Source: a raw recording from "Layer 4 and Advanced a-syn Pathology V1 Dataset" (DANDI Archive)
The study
Alpha-synuclein preformed fibrils, which seed Lewy-like aggregates, were injected into mouse primary visual cortex (V1), and neuronal calcium was imaged there in vivo months later. Controls cannot be told apart: the file does not say whether this mouse got fibrils.

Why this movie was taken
It is one of many runs, spontaneous or with visual stimulation, collected to follow activity at an advanced stage (11-13 months after injection). Live Thy1-jRGECO1a mouse 1127, 13 months, two-photon. jRGECO1a, a red calcium indicator in excitatory neurons, brightens when they fire; it does not label aggregates. The run is labelled DG, read as drifting gratings; stimulus times are not stored. Left: fluorescence, fixed contrast. Right: same field, rise above each pixel's 30th percentile in this clip, black 0% to white +27%; fine speckle is noise, embossed edges are tissue motion. The clip is 59.6 s, 150 frames about 0.4 s apart, each averaging 4 raw frames (10 per s), from raw frames 640-1239 of 1500. Frames were rigidly aligned and smoothed in time and space, so brief events are blurred. Bleaching is uncorrected. Scale not recorded; the view may be rotated or mirrored.

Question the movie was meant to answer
Which parts of the field, if any, change in calcium signal during the run, when, and how are the changes distributed?

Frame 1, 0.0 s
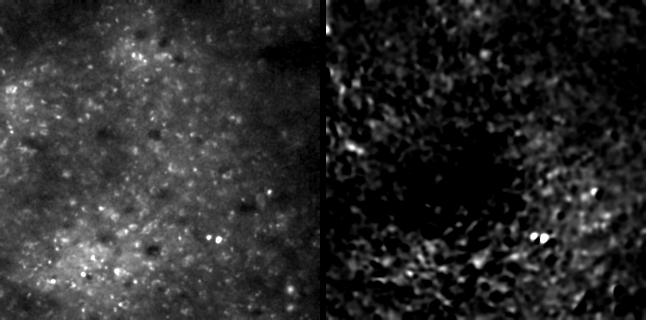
This is the primary visual cortex of a living, 13-month-old mouse, where excitatory neurons carry jRGECO1a. When such a neuron spikes, calcium enters through voltage-gated channels, binds the indicator and brightens it within tens of milliseconds; pumps and exchangers then clear the calcium over a longer time. Dense neuropil, the mesh of dendrites and axons, pools signals from many cells. In healthy V1, gratings drive orientation-selective neurons, while arousal and locomotion shift activity more broadly. The run asks which elements are active late after injection, although this animal may have received no fibrils.

At this moment the labelled tissue is mostly grainy neuropil with bright puncta and few clearly outlined cell bodies. Small dark gaps are probably unlabelled somata or vessels cut across, and the larger dark band may be a vessel's shadow. The neuropil on one flank and along the lower field sits modestly above its own baseline, while a central territory sits at or below it. That could be regional activity, but slow drift or bleaching could also produce it in an opening frame. The brightest pair of puncta have dark edges beside them, so tissue displacement may explain their apparent rise. Such steady puncta could be indicator trapped in lysosomes, known for jRGECO1a, or age-related lipofuscin; one frame cannot show firing.

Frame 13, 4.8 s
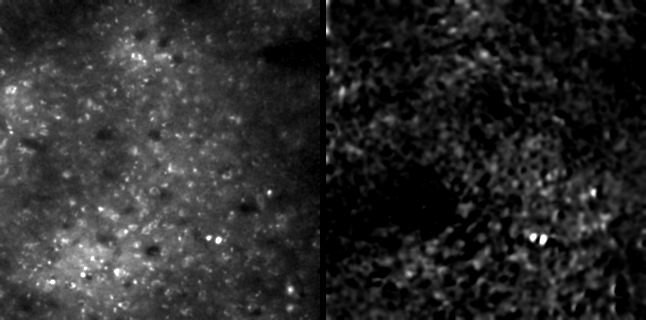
The neuropil at the centre regains signal while the depressed territory shrinks and shifts. Over the first 2 s the below-baseline zone extends sideways toward the flank opposite the vessel; from about 3 s its central part fills in, rising from about 6% below baseline to within 1% of it by 4.8 s, when only a smaller patch nearer the lower field remains. The change is gradual and regional, and no cell body shows a distinct transient.

Bleaching only removes signal, so it cannot explain this recovery, although it may add to the fall on the vessel-side flank, which starts highest and is already declining. Calcium climbing together in many dendrites and axons could refill the centre. However, the steady bright puncta inside the patch brighten by at least as large a fraction as the neuropil between them, and jRGECO1a puncta, known to be lysosomal in other mice (PMC4846379), are not expected to lead a calcium rise. A light loss that is lifting, such as less blood in vessels above the plane, or a local return of focus, is therefore the better explanation. Without stimulus times it cannot be called a grating response.

The bright pair and the nearby punctum stay raised throughout, with no clear rise and decay, so they still do not look like firing cells.

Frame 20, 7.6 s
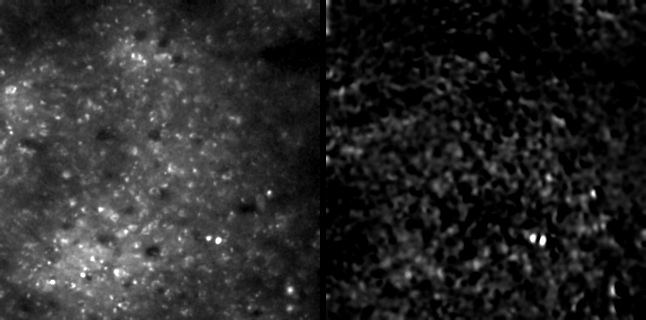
The last depressed patch of neuropil regains its signal, so the field becomes more even. The patch persists through 5.6 s, largely fills in by 6.4 s and is hard to pick out by 7.2 s. The central neuropil beside it is weakly raised around 6.4 s and then subsides, as does the vessel-side flank, while the upper field slips to or below its baseline by 7.6 s.

The patch had a rounded edge and was almost uniformly dark inside. Calcium falling in a mosaic of separate dendrites and axons would probably look patchier, and the steady puncta within it recover together with the neuropil. A passing shadow from something above the plane, or a local focus change, therefore remains more likely than a calcium recovery. The brief central rise could be pooled neuropil activity, but it is small and has no active cell body within it. The upper decline could be reduced activity or further optical drift.

The bright pair stays raised throughout, again without a spike-like transient, and the nearby punctum dims together with the flank around it.

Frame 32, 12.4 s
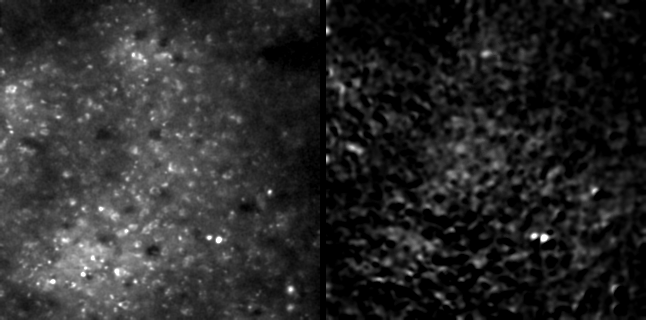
The central neuropil gains a weak, diffuse signal from about 9 s, and it is still raised at 12.4 s. It has no sharp border and no clearly active soma inside it, so it cannot be the firing of one cell; a small pooled calcium rise across many dendrites and axons, or a slow change in focus or in light reaching the plane, could produce it. It outlasts the brief central rise near 6.4 s, but it reaches only about 6% above baseline and cannot be tied to a grating.

The vessel-side flank dips at 8-9 s, recovers to about 7% above baseline by 10.8 s and then eases. The nearby punctum follows it, falling at 8-9 s and returning by 10.8-11.6 s, while the bright pair changes less. A steady punctum that rises and falls with the neuropil around it suggests that both share a change in light or focus, rather than that the punctum is firing.

Embossed edges appear in the upper flank neuropil around 9-10 s and across the lower field at 12.4 s, but the sideways shift behind them is less than one display pixel, so it reshapes the puncta more than it creates the regional changes.

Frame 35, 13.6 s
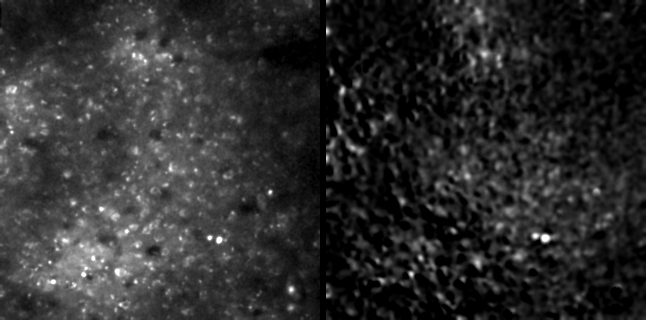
The weakly raised neuropil loses its central focus and spreads toward the bright pair, while a second patch rises in the upper field. The central patch is still distinct at 12.8 s; by 13.2-13.6 s a faint, grainy signal fills the tissue between it and the pair and reaches the vessel-side flank. The upper patch appears by 13.2 s and is stronger at 13.6 s, around puncta that were already bright.

Calcium rising in scattered dendrites and axons could do this. The embossing changes direction at the same time, but the tissue moves by less than half a display pixel and the spread remains when that shift is allowed for, so sideways displacement is not its cause. On the flank and in the upper patch the steady puncta brighten at least as much as the neuropil between them. That fits a change in focus or in the light reaching the plane, and it leaves a calcium contribution unproven.

No cell body shows a distinct transient. The bright pair persists with little true change in brightness, again unlike a firing cell.

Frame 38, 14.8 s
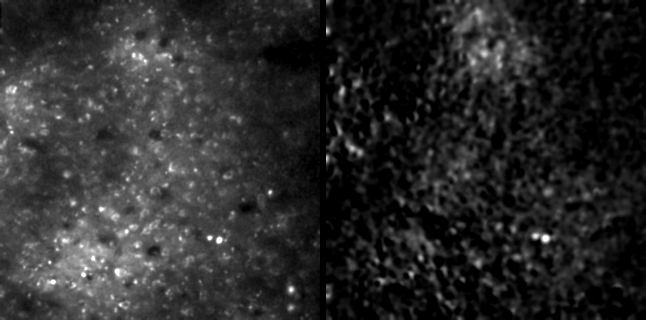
The upper neuropil keeps gaining signal while the neuropil around the centre and toward the vessel-side flank eases, remaining a few per cent above baseline at the centre. At 13.6 s the upper rise sat mostly on a few bright puncta; by 14.4-14.8 s the tissue between them has filled in, making a broader, diffuse patch, about 7% above baseline, around small dark gaps. Over the same 1.2 s, the faint signal that had spread toward the bright pair thins out, most clearly by 14.8 s.

Opposite changes in neighbouring regions argue against bleaching or a uniform brightness change, and the upper rise is too large and smooth for the tiny sideways shift that remains. A pooled calcium rise in local dendrites and axons is possible. However, the upper puncta and the neuropil between them brighten by similar fractions, as they would if vessels above let more light through; in GFP-labelled cortex such changes reach the size of activity signals (PMC12119086). A tilt in focus could also raise one region and lower another.

One small round spot near the fading flank stays visible, but too weakly to call a firing cell. The nearby punctum dims with the flank neuropil, which points to a shared optical change, and the bright pair is almost unchanged.

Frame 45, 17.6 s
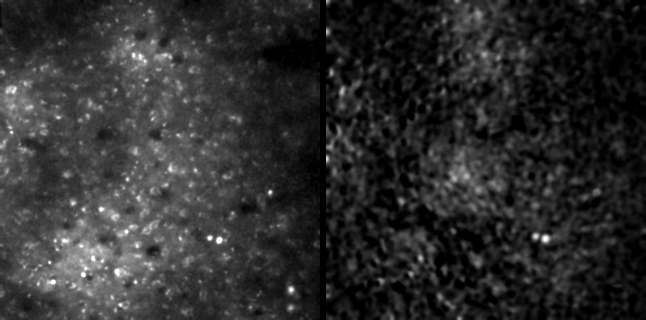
The central neuropil is regaining signal as the upper patch subsides. The centre starts to fill in at about 15.2-15.6 s, while the upper rise is still strong, and a compact focus with a diffuse surround stands out by 16.8 s and reaches about 8% above baseline by 17.6 s. The upper patch peaks near 8% at about 15.6 s, then loses roughly a third of its rise and stays weakly raised.

The two rises overlap, so they are not a strict seesaw, which makes a simple tilt in focus less likely. The embossing and the crescent-shaped spots on the far flank soften while the centre brightens, so sideways displacement does not explain it either. Shared input reaching many dendrites and axons could raise calcium in this way. Yet the puncta in the centre brighten more than the neuropil between them, as more light or sharper focus would make them do, so slow changes in blood above the plane remain at least as likely. A grating cannot be assigned.

No soma fires distinctly within either patch. The bright pair persists, with only slow, small changes.

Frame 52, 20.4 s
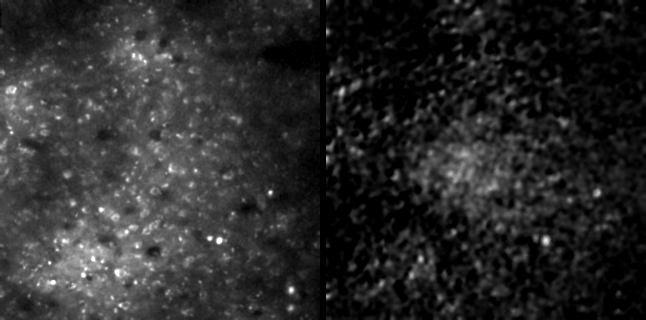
The central neuropil first holds its weak rise, softens slightly around 18.4-19.6 s, then brightens and widens at 20.0-20.4 s into a broad patch reaching toward the nearby punctum. The upper neuropil keeps a faint remnant until about 19.6 s, then drops to or below baseline, as tissue toward the vessel-side flank had begun to do by 19.2 s.

A pooled calcium rise across many dendrites and axons fits the diffuse centre, and renewed growth after a partial dip suggests fluctuating local input rather than one event decaying. However, the upper loss accelerates just as the centre grows and slanted embossing appears between them, so a focus tilt is again more plausible than I judged at 17.6 s.

The smaller member of the bright pair fades while the larger persists, and the nearby punctum becomes a compact, steady spot from about 18.4 s. Neither shows a spike-like transient, and displacement, possibly in depth, could explain both. No soma fires distinctly.

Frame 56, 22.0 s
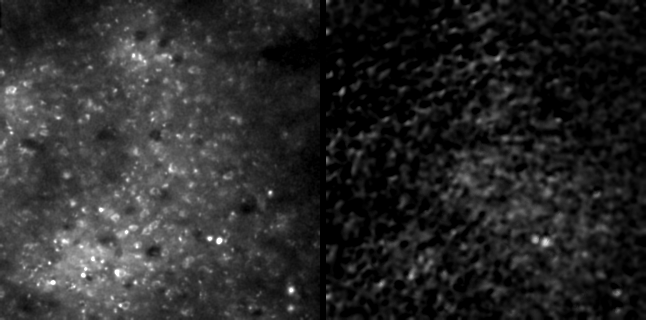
The central neuropil loses nearly half of its raised signal. It holds its broad rise through 20.8 s, falls from about 9% to 6% above baseline by 21.2 s and stays near 5% at 22.0 s as a grainy remnant. The loss is greatest at the former focus, while the vessel-side flank gains slightly at about 21.2 s, so the remaining signal lies closer to the bright pair.

A fall over about a second is compatible with calcium being cleared from many dendrites and axons once their shared input wanes. However, the steady puncta in the centre dim by at least as large a fraction as the neuropil, which a loss of light or of focus would produce more simply. Slanted embossing strengthens across the flank opposite the vessel and in the lower field, but the shift it marks is too small to account for the central fall. The upper neuropil shows no matching broad rise, which gives little support to the focus tilt I favoured at 20.4 s.

The smaller member of the bright pair returns from 21.2 s while the nearby punctum fades. Such exchanges fit puncta shifting slightly in depth rather than firing, and no soma shows a distinct transient.

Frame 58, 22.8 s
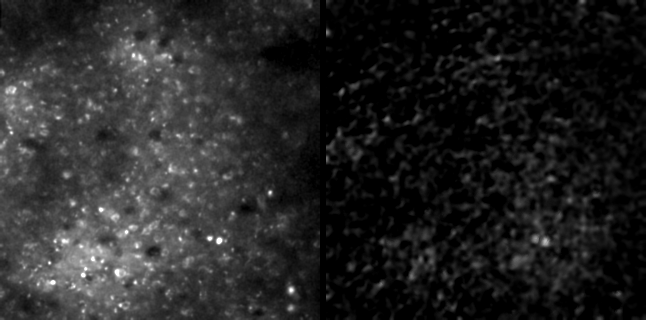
The central neuropil finishes its decline, falling from about 5% to 1% above baseline and leaving most of the tissue near or below baseline. The former focus is largely gone by 22.4 s, and by 22.8 s the faint grain between it and the bright pair has thinned too. The weak patch just above the centre also disappears, and only a weak haze remains around and just below the pair.

The embossing on the flank opposite the vessel softens over the same 0.8 s, yet the centre does not recover, so sideways displacement did not cause the loss. Calcium being cleared from many dendrites and axons after shared input wanes could contribute. However, puncta in the centre dim by a larger fraction than the neuropil between them, and both members of the bright pair read dimmer, although neither has behaved like a firing cell. A small focus shift or more light-absorbing blood above the plane could dim puncta and neuropil alike, so much of the loss is probably optical. No soma shows a distinct transient.

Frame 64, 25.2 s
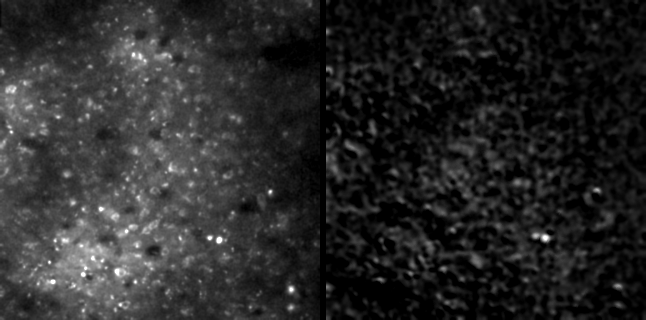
The central neuropil begins a weak, diffuse recovery, and the vessel-side flank brightens with it toward the end. Faint grain returns at the centre around 23.6-24.0 s, evens out by 24.4 s and gathers into a low, broad patch, about 4% above baseline, at 24.8-25.2 s. This could be calcium climbing again in many dendrites and axons as shared input returns, but it is weaker than the rise near 20 s and contains no clearly firing soma, and the central puncta brighten along with the neuropil.

The embossing slants one way through 24.0 s, nearly vanishes at 24.4 s, then returns with the opposite slant. The reversal is a step of less than one display pixel in the residual shift. Because the shift drifts smoothly on either side, it is probably an alignment step over slow tissue drift rather than a sudden body movement. The bright pair is dimmest near 24.0-24.4 s, then brightens slightly as the flank does, and the nearby punctum gains more strongly. Some of that gain remains once the step is allowed for, so a change in depth or in light above the plane probably contributes. None of these puncta shows a spike-like transient.

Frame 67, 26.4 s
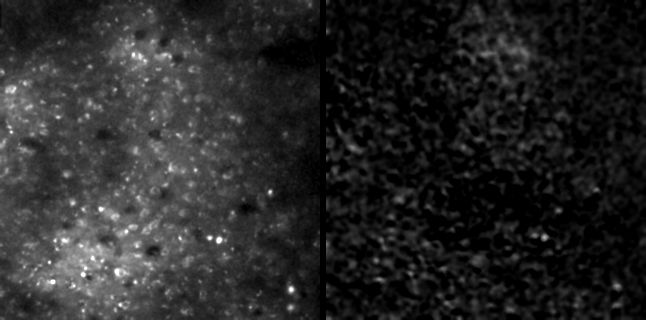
The upper neuropil gains a diffuse signal while the central neuropil loses its recovery and the tissue between the centre and the bright pair falls below baseline. At 25.6 s the central rise is still present, spread thinly toward the pair. By 26.0 s it has broken up as a patch forms in the upper field, and by 26.4 s the upper patch is broader and a dark zone has opened above the pair.

Calcium rising in one set of dendrites and axons as it clears from another could do this, and the embossing relaxes as the upper patch grows. However, a faint oval profile beside the dark gap near the nearby punctum, visible at 25.2 s, disappears by 26.4 s, while that punctum's crescent and the bright pair dim together. This suggests the plane shifted in depth there, so a focus tilt, which I discounted at 22.0 s, deserves more weight. No soma shows a distinct transient.

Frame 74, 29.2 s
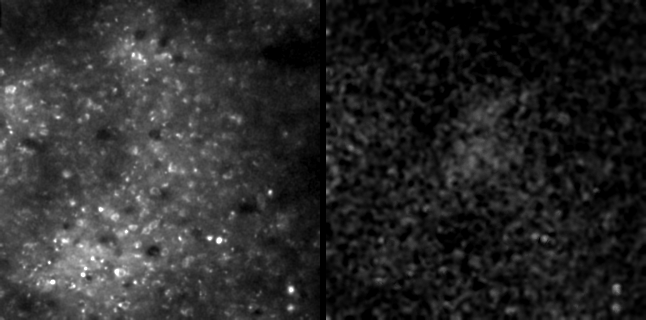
The upper neuropil gives up its raised signal and the central neuropil takes it up. The upper patch holds through 27.2 s while its signal extends downward. It thins to a remnant by 28.0 s, when no region has a strong focus. A weak central grain at 28.4 s then fills in, forming a broad, oblique patch about 6% above baseline at 29.2 s, with the upper tissue near baseline. Most other regions, the vessel-side flank included, brighten slightly in the same last 0.8 s.

The new patch is diffuse and embossing around it is slight, so sideways displacement does not explain it. Calcium could be rising together in many dendrites and axons, on top of a weaker field-wide rise. However, the central puncta brighten at least as much as the neuropil between them, and the dark zone above the bright pair also moves: it spreads through the lower field by 27.2 s, lies nearer the vessel-side flank at 28.0 s, then largely fills in. A changing focus or a passing shadow could therefore produce the exchange equally well.

The smaller member of the bright pair recovers a little while the larger holds nearly steady, and two puncta nearer the lower edge brighten more clearly, probably through a depth shift. No soma shows a distinct transient.

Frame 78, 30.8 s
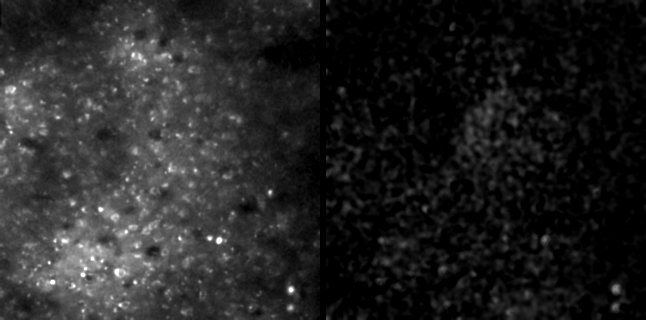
The central neuropil completes its rise and then quickly loses it. Its diffuse signal strengthens and spreads toward the lower field until about 30.0 s, weakens by 30.4 s, and at 30.8 s survives only as grain in the upper part of the former patch. This slow build and faster loss resembles the episode near 20-22 s, in much the same tissue. Calcium rising across many dendrites and axons, then clearing as shared input stops, could explain both.

The decline is not confined to the centre, however. By 30.8 s most flanks and the upper field have also fallen to or below baseline, while a faint rise appears along the lower edge. A brain-wide drop in arousal could quiet neuropil this broadly, but so could a depth shift or more absorbing blood above. The two puncta near the lower edge stay bright, arguing against a uniform light loss. The smaller member of the bright pair fades while the larger persists, as depth displacement would predict. No soma shows a distinct transient.

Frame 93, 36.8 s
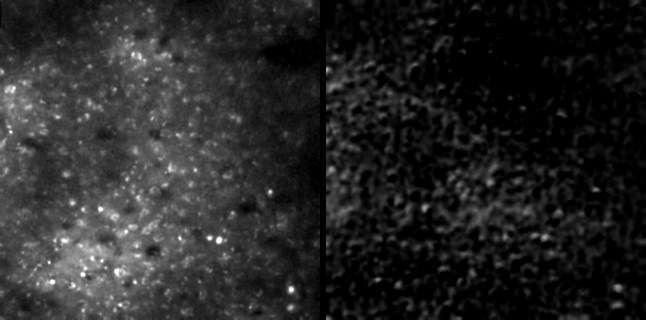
The neuropil signal rises broadly, then collapses across the centre and upper field and returns elsewhere. Faint grain fills the flank opposite the vessel by 32.0 s and a wide middle band by 32.8 s. At 33.6 s a rounded dark zone opens in the lower centre below a surviving upper-central patch. The centre is lowest, about 7% below baseline, at 34.8 s and the upper field, about 8% below, at 35.6 s. The opposite flank and then the lower centre recover by 36.0-36.8 s.

Waning shared input could lower calcium in many dendrites and axons, but the puncta dim too: those in the centre lose more than the neuropil between them, the nearby punctum falls by over 10% and the bright pair by a few per cent, all recovering as the tissue does. Light absorbed by blood above, or a focus change, therefore explains most of this dip better than silence. The centre and upper field darken where they had earlier brightened, which suits a fixed structure above them more than a shadow sweeping across.

A compact spot on the opposite flank brightens from about 31.6 s, peaks at 32.8-33.2 s about 15% above baseline, falls by half by 34.0 s and fades over the next 2 s. The neuropil around it changes by 3% or less and the bright punctum beside it does not follow. It is the first good candidate for a cell's or process's calcium transient, though an out-of-plane punctum could mimic it.

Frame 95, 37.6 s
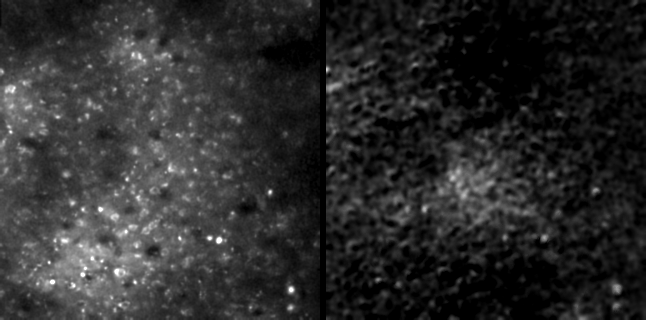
The central neuropil keeps gaining signal, and its weak, broad recovery gathers into a compact focus with a diffuse surround, from about 2% to nearly 8% above baseline by 37.6 s. The gain is strongest there but not confined to it: both flanks rise as well, so the whole field brightens within 0.8 s. The shift behind the embossing hardly changes meanwhile, so the recovery I called suspect at 36.8 s is less likely to be sideways displacement. It also returns to much the same tissue as the episodes near 20 and 30 s, which suggests a recurrently active territory or a recurring optical change.

Shared input raising calcium in many dendrites and axons could give such a rise. However, the small bright elements in the focus hold their positions and brighten by more than twice the fraction of the tissue between them. Steady puncta should not do that if only the neuropil were active, so clearing of blood above the plane after the preceding dip, or a sharper focus, probably contributes much of it.

The upper dark zone contracts, and the lower field gains only slightly. The nearby punctum brightens with the vessel-side flank while the bright pair holds steady. No soma shows a distinct transient.

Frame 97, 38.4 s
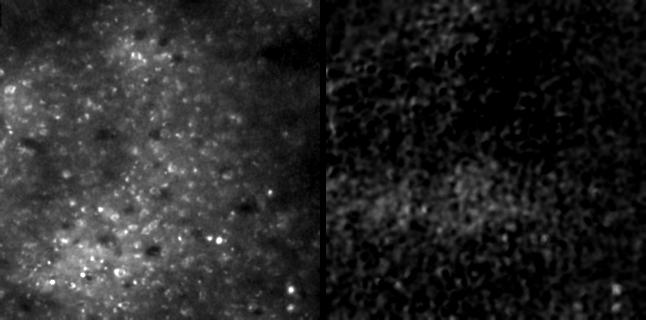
The central neuropil begins to lose its raised signal, mostly in the last 0.4 s. Its focus is still strong at 38.0 s, but by 38.4 s it has dimmed to a diffuse remnant, while weak signal persists beside it toward the flank opposite the vessel. Together they form a broken band across the middle of the lower field. Calcium clearing from many dendrites and axons as shared input wanes could do this, with neighbouring processes still active.

The loss is wider than that territory, however: the upper flank opposite the vessel and the vessel-side flank fall to or near baseline together, while the lower field regains faint grain and the upper edge brightens slightly. Such opposite changes do not fit uniform light loss, but they do fit a focus shift or moving shadow as well as redistributed activity. The nearby punctum fades while the bright pair persists, so a local depth change probably contributes. No soma shows a distinct transient.

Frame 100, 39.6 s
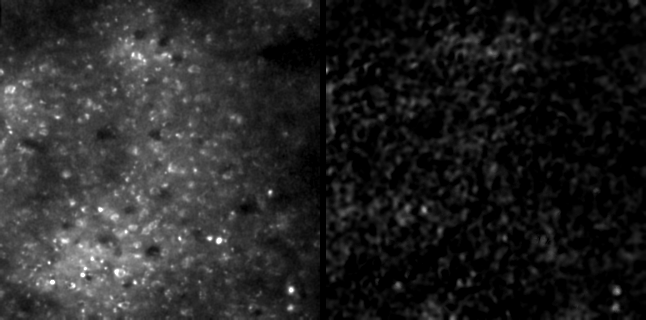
The neuropil loses its mid-field band in two steps. The central part falls first, leaving only a thin remnant by 38.8 s and almost nothing by 39.2 s. The patch toward the flank opposite the vessel stays raised through 39.2 s, then breaks into faint grain by 39.6 s. Calcium clearing at different times from two groups of dendrites and axons, as input to each wanes, could produce this stagger. However, puncta in the central tissue lose about twice the fraction that the neuropil between them loses, so a light or focus change sweeping sideways is at least as likely.

Meanwhile the upper dark zone fills with weak, scattered grain and a faint band rises in the upper neuropil, so the overall pattern flattens rather than dimming uniformly. Small crescents there suggest that displacement contributes a little.

A compact spot beside the fading flank patch stays visible and looks slightly stronger at 39.6 s. It matches an already bright punctum and shows no clear rise and decay, so a shift in position or focus is likelier than firing. The bright pair also persists, and no soma shows a distinct transient.

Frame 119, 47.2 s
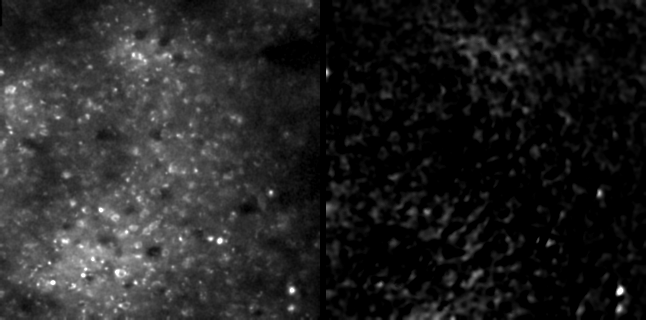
The central neuropil regains weak signal three times and loses it three times, while the upper neuropil is the more persistent territory. The central rises peak near 41.6, 43.6 and 46.4 s at only 3-4% above baseline, and each fades within about a second, to below baseline by 44.8 s and again by 47.2 s. The upper neuropil stays about 2-3% raised from 41.6 s on, ending as a compact patch. The whole field brightens faintly at the same moments as the centre, so these are not purely local events.

Fluctuating shared input to many dendrites and axons could produce these swings, and a recurring stimulus could pace them, though no stimulus time is known here. The last collapse is not only neuropil: steady puncta in the centre and the bright pair dim with it, which points to a loss of light or focus. The pair and the nearby punctum look more outlined at 47.2 s because the embossing changes direction, not because they brighten.

The compact spot beside the flank patch stays raised through 46.0 s, then weakens during this shift, supporting a steady punctum over a firing cell. No soma shows a distinct transient.

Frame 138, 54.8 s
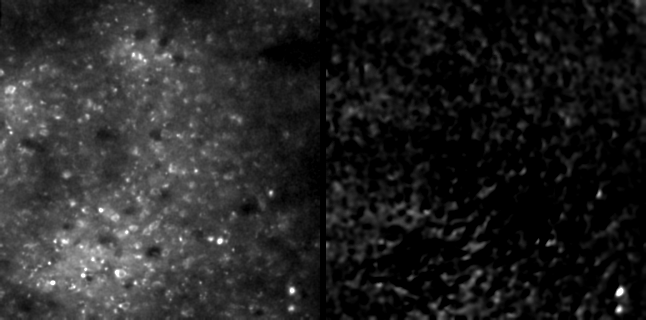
The middle neuropil rebuilds a weak, diffuse signal and then loses its central part. At 48.4-49.6 s the flank opposite the vessel carries mostly slanted, embossed streaks, and two compact spots that brighten there match puncta already present and fade as the streaks relax by 51.2 s, so displacement explains them better than firing. A low band then spreads from that flank toward the centre and is smooth at 52.4-53.6 s, with little embossing inside it. Calcium rising together in many dendrites and axons fits this band better than sideways motion. By 54.8 s the centre has dropped out, leaving grain on the flank.

A smooth dark zone opens just below the band from 52.4 s and reaches toward the bright pair by 53.6 s, so a focus tilt or passing shadow could still create the contrast. The upper signal becomes streaked and then largely fades, so that territory is less persistent than I suggested at 47.2 s. No soma shows a distinct transient.

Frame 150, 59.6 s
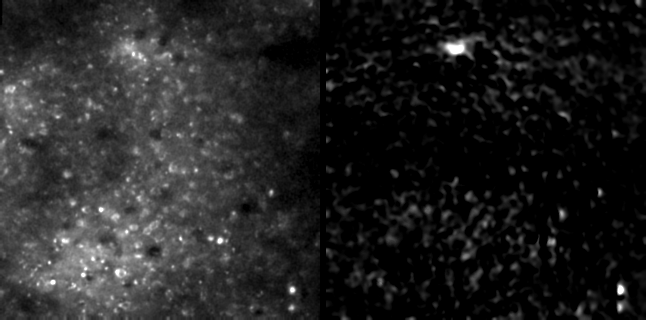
A small group of processes or a single cell in the upper neuropil probably fires at the very end, giving the strongest local calcium rise in these notes. Next to the long-standing upper puncta, a compact spot with a diffuse halo appears between 58.8 and 59.6 s, reaching or nearing the top of the +27% scale. The raw fluorescence there also gains a haze, as calcium binding jRGECO1a in a soma or dendrite near the plane would produce. The tissue shifts at the same time, as the bright pair's changed outline shows, but other bright puncta show no comparable jump, so displacement alone is less likely. The clip ends before any decay, so firing remains unconfirmed, and neither a grating nor pathology can be assigned as its cause.

Before this, the band on the flank opposite the vessel fades by 56.4 s amid arc-shaped embossing. The central neuropil then sits broadly at or below baseline, while weak grain persists in the lower field. That loss could reflect waning shared input, but tissue motion coincides with its start.

